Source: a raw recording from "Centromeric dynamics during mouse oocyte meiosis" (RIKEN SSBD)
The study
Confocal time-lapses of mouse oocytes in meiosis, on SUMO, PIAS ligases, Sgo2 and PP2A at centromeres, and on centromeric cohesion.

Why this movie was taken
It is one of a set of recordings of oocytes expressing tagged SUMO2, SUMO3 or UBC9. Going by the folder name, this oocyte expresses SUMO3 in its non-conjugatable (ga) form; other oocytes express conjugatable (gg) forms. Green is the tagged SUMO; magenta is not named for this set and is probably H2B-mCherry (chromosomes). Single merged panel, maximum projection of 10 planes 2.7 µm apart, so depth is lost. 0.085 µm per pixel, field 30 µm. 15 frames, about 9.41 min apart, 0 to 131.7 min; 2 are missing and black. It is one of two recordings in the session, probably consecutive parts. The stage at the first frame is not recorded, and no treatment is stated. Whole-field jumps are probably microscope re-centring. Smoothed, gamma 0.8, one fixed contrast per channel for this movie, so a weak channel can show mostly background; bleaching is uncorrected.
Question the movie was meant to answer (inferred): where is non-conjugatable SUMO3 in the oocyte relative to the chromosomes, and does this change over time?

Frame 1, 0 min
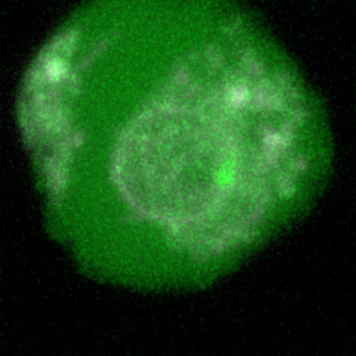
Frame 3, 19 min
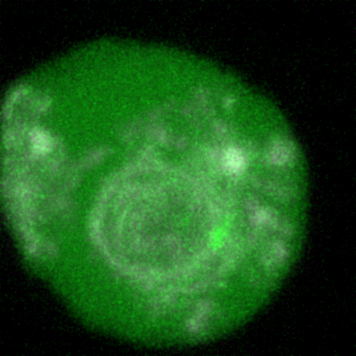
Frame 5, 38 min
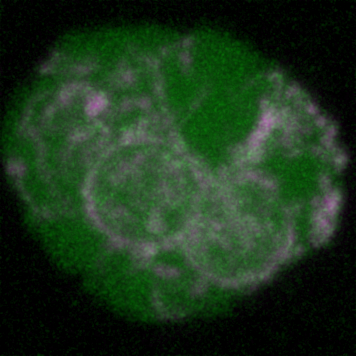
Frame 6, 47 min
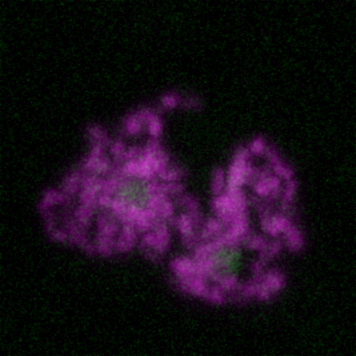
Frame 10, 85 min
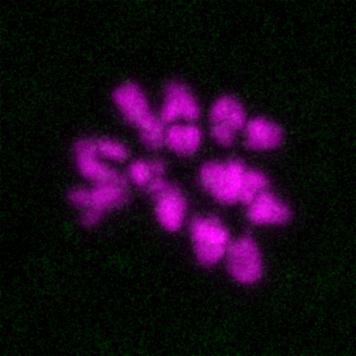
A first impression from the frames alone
The germinal vesicle loses part of its SUMO3 while its border is still sharp, so release looks two-step. Seen: at 28 min the nucleus is full of SUMO3. At 38 min it is clearly dimmer, with a continuous border and a slight even rise in the cytoplasm. By 47 min the border and the nuclear pool are gone. Established: in other oocytes, such as starfish, nuclear pores become leaky before the envelope ruptures. Inference: this mouse germinal vesicle passes through a partly permeable state lasting minutes. Free tagged SUMO3, a small protein, would report it sensitively. Changed import or export is an alternative, because small proteins exchange constantly and loss of active retention would look the same.

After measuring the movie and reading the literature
Mouse egg nucleus dims before its outline goes
In 3 of 6 mouse eggs filmed as their nucleus broke down, one frame caught the nucleus with about 40% of a fluorescent protein already lost but its outline still whole, which fits a wall that turns leaky first, although leakiness itself was not tested.

An egg must dismantle its large nucleus before it can divide. Does the wall fail all at once?

The tests that would decide this cannot be run: there is no inert protein, envelope or pore marker, unprojected stack or faster imaging. What follows is a pattern, with its cause inferred.

Seen: in this SUMO3ga oocyte the chromatin-free nuclear signal holds for 28 min (90 to 97), is 57 at 38 min, and is nearly gone at 47 min. At 38 min the nuclear area and edge sharpness are unchanged and the dimming is even. The cytoplasm brightens: unclipped pixels go from 19% to 44% to 64%. Mean chromosome signal is constant, though its median on chromatin falls 8-18% in the three partial oocytes.

Count: 3 of 6 oocytes show partial loss with a sharp border, two SUMO3ga and one UBC9. A fourth, L8, shows a later residue. Neither conjugatable-SUMO oocyte shows it (0 of 2); their signal rises just before it goes. At 9.4-min steps a miss is expected, but these give no support.

A one-sided leak was tested: planted plumes, the weakest 12% of nuclear level, exceeded the real partial frames in 11 of 11 positions per oocyte. Weaker plumes were not tried. The projection cannot produce the drop or the cytoplasmic rise, but it can hide a small tear facing the lens and soften the border's true state. Smoothing and black clipping make cytoplasmic amounts unreliable. One frame per oocyte is too sparse to tell a step from a decay.

My reading (about 60%) is a leaky envelope before collapse. Leaving out this movie, which was chosen for the effect, 2 of 5 oocytes imply a partial state of roughly 0.5-8 min; half a minute is unlikely (0.025), one minute is not excluded (0.09). Against it, UBC9 cytoplasm had made only 29% of its rise when 40% of nuclear signal was lost; the SUMO3ga oocytes had made 58% and 50%. Changed import, export or retention (about 27%) would look the same. "Two-step" is not shown.

The biology is known. The nearest paper I opened, on starfish oocytes, describes pore disassembly with leakage of proteins and dextrans up to about 70 kDa through an intact envelope, then abrupt rupture, in all species studied in detail (PMC7028370); C. elegans pores come apart stepwise (PMC10355831). What is left is three mouse oocytes caught part-way. The source paper could not be read and the record is silent.

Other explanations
(a) Changed import, export or nuclear retention with the pore barrier intact: about 27%. It would give the same even dimming, sharp border and cytoplasmic gain. UBC9 behaving like SUMO3ga does not exclude it, as both may be actively transported or bound. No test available.
(b) Small local tear: about 10%. For: fast diffusion would flatten a weak plume, and a projection hides tears facing the lens. Against: no plume at 12% of nuclear level over 20 degrees.
(c) Laser, focus, bleaching or scaling: about 2%. Against: mean chromosome signal constant, cytoplasm rises, L23 not dimmed at frame 5. The 8-18% fall of the chromatin median goes weakly in its favour.
(d) Degradation of the tagged protein: about 1%. Against: cytoplasm gains and stays up.
Nuclear swelling cannot explain it: area changes 0-6%.

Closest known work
Nearest, opened: PMC7028370 (starfish oocytes). It states that in all species studied in detail, breakdown begins with partial permeabilisation by pore disassembly, letting proteins and dextrans up to about 70 kDa leak while the envelope is intact, then sudden rupture. Same: small proteins leave before the border is lost. Differs: dextrans, membrane and pore markers and second-scale imaging there; SUMO3ga/UBC9 in mouse at 9.4 min here. Left as new: only three mouse oocytes caught in a partial state, with a loose duration.
PMC10355831 (opened; C. elegans zygote): stepwise pore disassembly causing permeabilisation; differs in cell type and markers.
PMC7188254 (opened; mammalian oocytes): lamin C2 lost after breakdown; passages read give no leakage timing.
PMC4616058 (opened; mouse oocyte SENP3, SUMO-2/3): passages read have no live SUMO release.
Lénárt 2003 and Dultz 2008, cited in PMC7028370, were not opened (the ids tried were not in the open collection).

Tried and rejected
Automatic masks after nuclear collapse found chromatin, not the nucleus, and were not used. Absolute mass balance was dropped: 19-34 fold dilution predicts the right order of cytoplasmic rise, but black clipping prevents a test. The first cytoplasm estimate (26-66% of the rise) depended on extrapolation; the fixed-distance repeat gave 29-58%. The 3-of-6 duration odds were replaced by 2-of-5 odds that omit the discovery movie. A gg-versus-ga difference is too few to claim.

